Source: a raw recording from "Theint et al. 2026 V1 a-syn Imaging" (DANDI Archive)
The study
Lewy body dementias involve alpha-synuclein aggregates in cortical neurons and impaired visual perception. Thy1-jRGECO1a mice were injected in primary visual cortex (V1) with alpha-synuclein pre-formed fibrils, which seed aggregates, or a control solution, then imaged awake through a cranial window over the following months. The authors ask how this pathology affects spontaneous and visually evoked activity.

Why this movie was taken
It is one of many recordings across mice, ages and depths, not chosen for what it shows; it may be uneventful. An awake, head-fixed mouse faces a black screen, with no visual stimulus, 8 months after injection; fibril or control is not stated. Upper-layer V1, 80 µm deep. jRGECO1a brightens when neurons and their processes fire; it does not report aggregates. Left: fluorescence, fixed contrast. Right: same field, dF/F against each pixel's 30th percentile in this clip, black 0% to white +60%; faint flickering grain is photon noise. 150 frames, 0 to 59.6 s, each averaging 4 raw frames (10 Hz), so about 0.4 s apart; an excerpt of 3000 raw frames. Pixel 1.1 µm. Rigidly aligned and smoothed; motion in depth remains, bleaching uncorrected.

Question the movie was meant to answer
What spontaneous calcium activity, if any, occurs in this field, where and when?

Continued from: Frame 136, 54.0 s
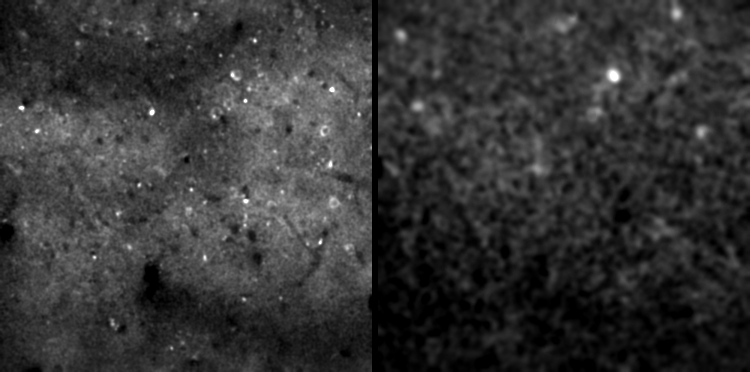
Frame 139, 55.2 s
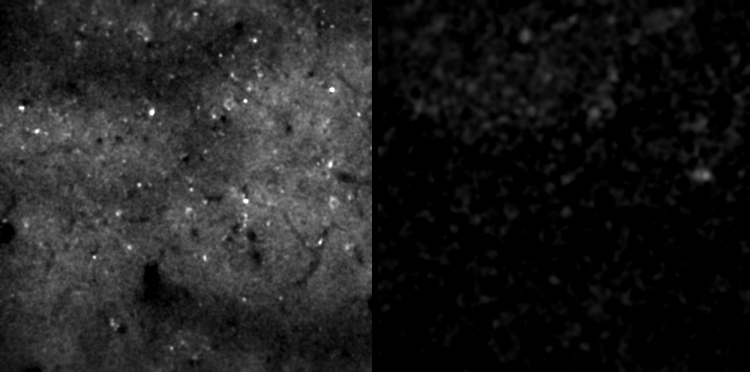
The shared rise peaks and then drains away in steps into another deep lull. At 54.4 s dendrites and axons brighten further, now including the tissue around the large vessel that had lagged, so common input probably reached more processes. By 54.8 s the lower field is largely quiet while the upper field stays raised, and by 55.2 s only a faint upper excess remains.

Neurons peak at different times within this event. In the small-cell group, the upper source dims from its 54.0 s maximum as the ring-shaped soma below it strengthens at 54.4 s, then both fade in place, consistent with separate bursts. A source near the upper lateral margin also peaks at 54.4 s. A soma above the large vessel comes on at 54.4 s, outlasts the neuropil at 54.8 s and is nearly gone one frame later.

The ring-shaped soma that appeared at 54.0 s loses its ring by 54.8 s, consistent with a burst ending. Since the indicator follows input within a few tenths of a second, the stepwise, upper-last fall probably means that shared input faded from the lower field first. The last weak source, at 55.2 s, borders a bright point and could be displacement.

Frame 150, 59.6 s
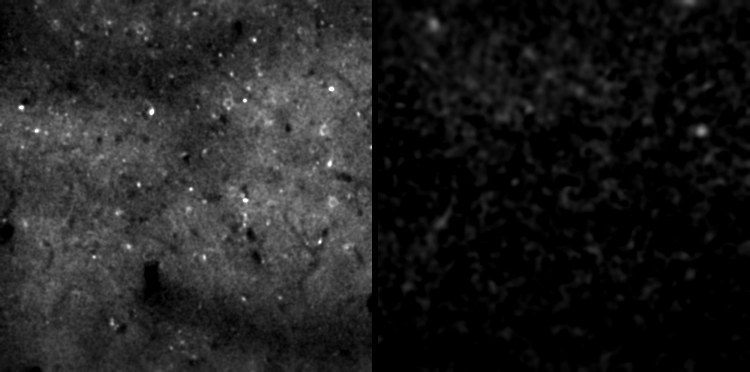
The upper-layer network ends the clip in sparse, sequential firing without another strong shared rise. At 56.0 s a ring-shaped soma and a round soma near it light up on the lateral side opposite the small-cell group. The ring-shaped soma has faded by 56.4 s, while its neighbour, the round cell that fired strongly at 44.4 s, climbs to a peak at 56.4 s, weakens at 56.8 s and is raised again at 57.2 s during a brief, modest neuropil rise. Such a rebound in one place points to repeated bursts rather than slow clearance.

The network is nearly silent at 57.6 s. Weak spots at 58.0 s mostly overlap or border stable bright points, so displacement could explain them. Neuropil rises faintly over much of the field at 58.4 s, then falls back by 59.6 s outside the upper field, where low baseline in the vessel shadow may exaggerate dF/F.

Three well-separated sources are raised at 59.6 s. One is a ring-shaped soma not evident at 55.2 s and already bright at 59.2 s; the same cell fired at 10.0, 27.2 and 54.0 s, so that neuron probably spiked again. A faint oblique streak may be a dendrite.

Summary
Upper-layer V1 combines sparse, recurrent firing of excitatory neurons with shared rises in the surrounding dendrites and axons, probably driven by common cortical or arousal-related input. Field-wide rises of about 7–16% peaked near 1.2, 10.4–13.2, 16.8, 22.0, 30.0–30.4, 36.4, 38.0, 50.8, 52.8 and 54.4 s, most falling to rest within one or two frames; the largest, at 30.0 s, drained over 1.5 s. In V1 of these mouse lines the somatic signal halves in about 0.11–0.18 s (PMC6181368), so such falls need no loss of focus, and stored bright points kept their brightness through them. Individual neurons kept their own timing. One large ring-shaped soma fired in the 22 s event, fell silent, fired again at 24.0–25.2 s, and returned at 29.2–31.2 and 34.4–38.0 s. A compact soma near the small cells fired from 4.0 s to 50.4 s, most strongly at 29.2, 34.8 and 50.4 s. Several somata lit together with a process. The clip ended with sparse firing.

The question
The movie answers this for the imaged plane. Spontaneous calcium activity does occur: ring-matched somatic transients across the field, probable dendritic events, and intermittent neuropil rises. The clearest evidence is the soma with its process at 11.2 and 43.2 s, the compact soma with its process at 29.2 s, the ring-shaped soma with its process at 38.0 s, and the small-cell neuron at 36.4 and 53.6–54.0 s. Near-silent frames at 14.0, 32.8 and 51.2 s provide contrast. Lateral shifts were under about half a pixel and no common depth change was evident, though small ones cannot be excluded. Spike counts and onset order remain uncertain because the baseline comes from the same clip and sampling is 0.4 s. No pupil or running record accompanies the clip, so the source of the shared input is a guess. With treatment unstated, nothing here shows an effect of synuclein.

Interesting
1. Neurons differ in how far they follow the neuropil. The large soma and the compact soma each rose on about 14 separate occasions, partly with the field (correlation about 0.4 and 0.3), while the soma with the oblique process did not follow it (about −0.1). They may sit at different points on a spectrum of population coupling. Moderate confidence from one minute of recording; longer volumetric imaging with neuropil subtraction, pupil and running records would test it.

2. Thin processes lit at 16.8 and 36.4 s, and a branched structure at 48.0 s shared its place with a source at 1.2–2.0 s. In other awake V1 recordings, layer 5 apical tufts show widespread events coupled to the soma, and their calcium rises with locomotion (PMC6974354), whereas layer 2/3–4 excitatory somata barely respond to locomotion in darkness (PMC5030095). The shared rises may therefore be partly deep-cell tufts. Low to moderate confidence; sparse labelling with simultaneous soma–dendrite imaging would test this.

3. Many bright points persist from 0.0 to 59.6 s, usually without matching dF/F rises, and show as dark holes when the neuropil rises. They are probably lysosomal indicator, which is known for jRGECO1a (PMC4846379, PMC6181368); lipofuscin is an alternative at this age. Fairly confident that most do not report firing. Spectral imaging, unlabelled age-matched mice and LAMP1 staining would identify them; phospho-synuclein staining could ask whether they associate with aggregates.

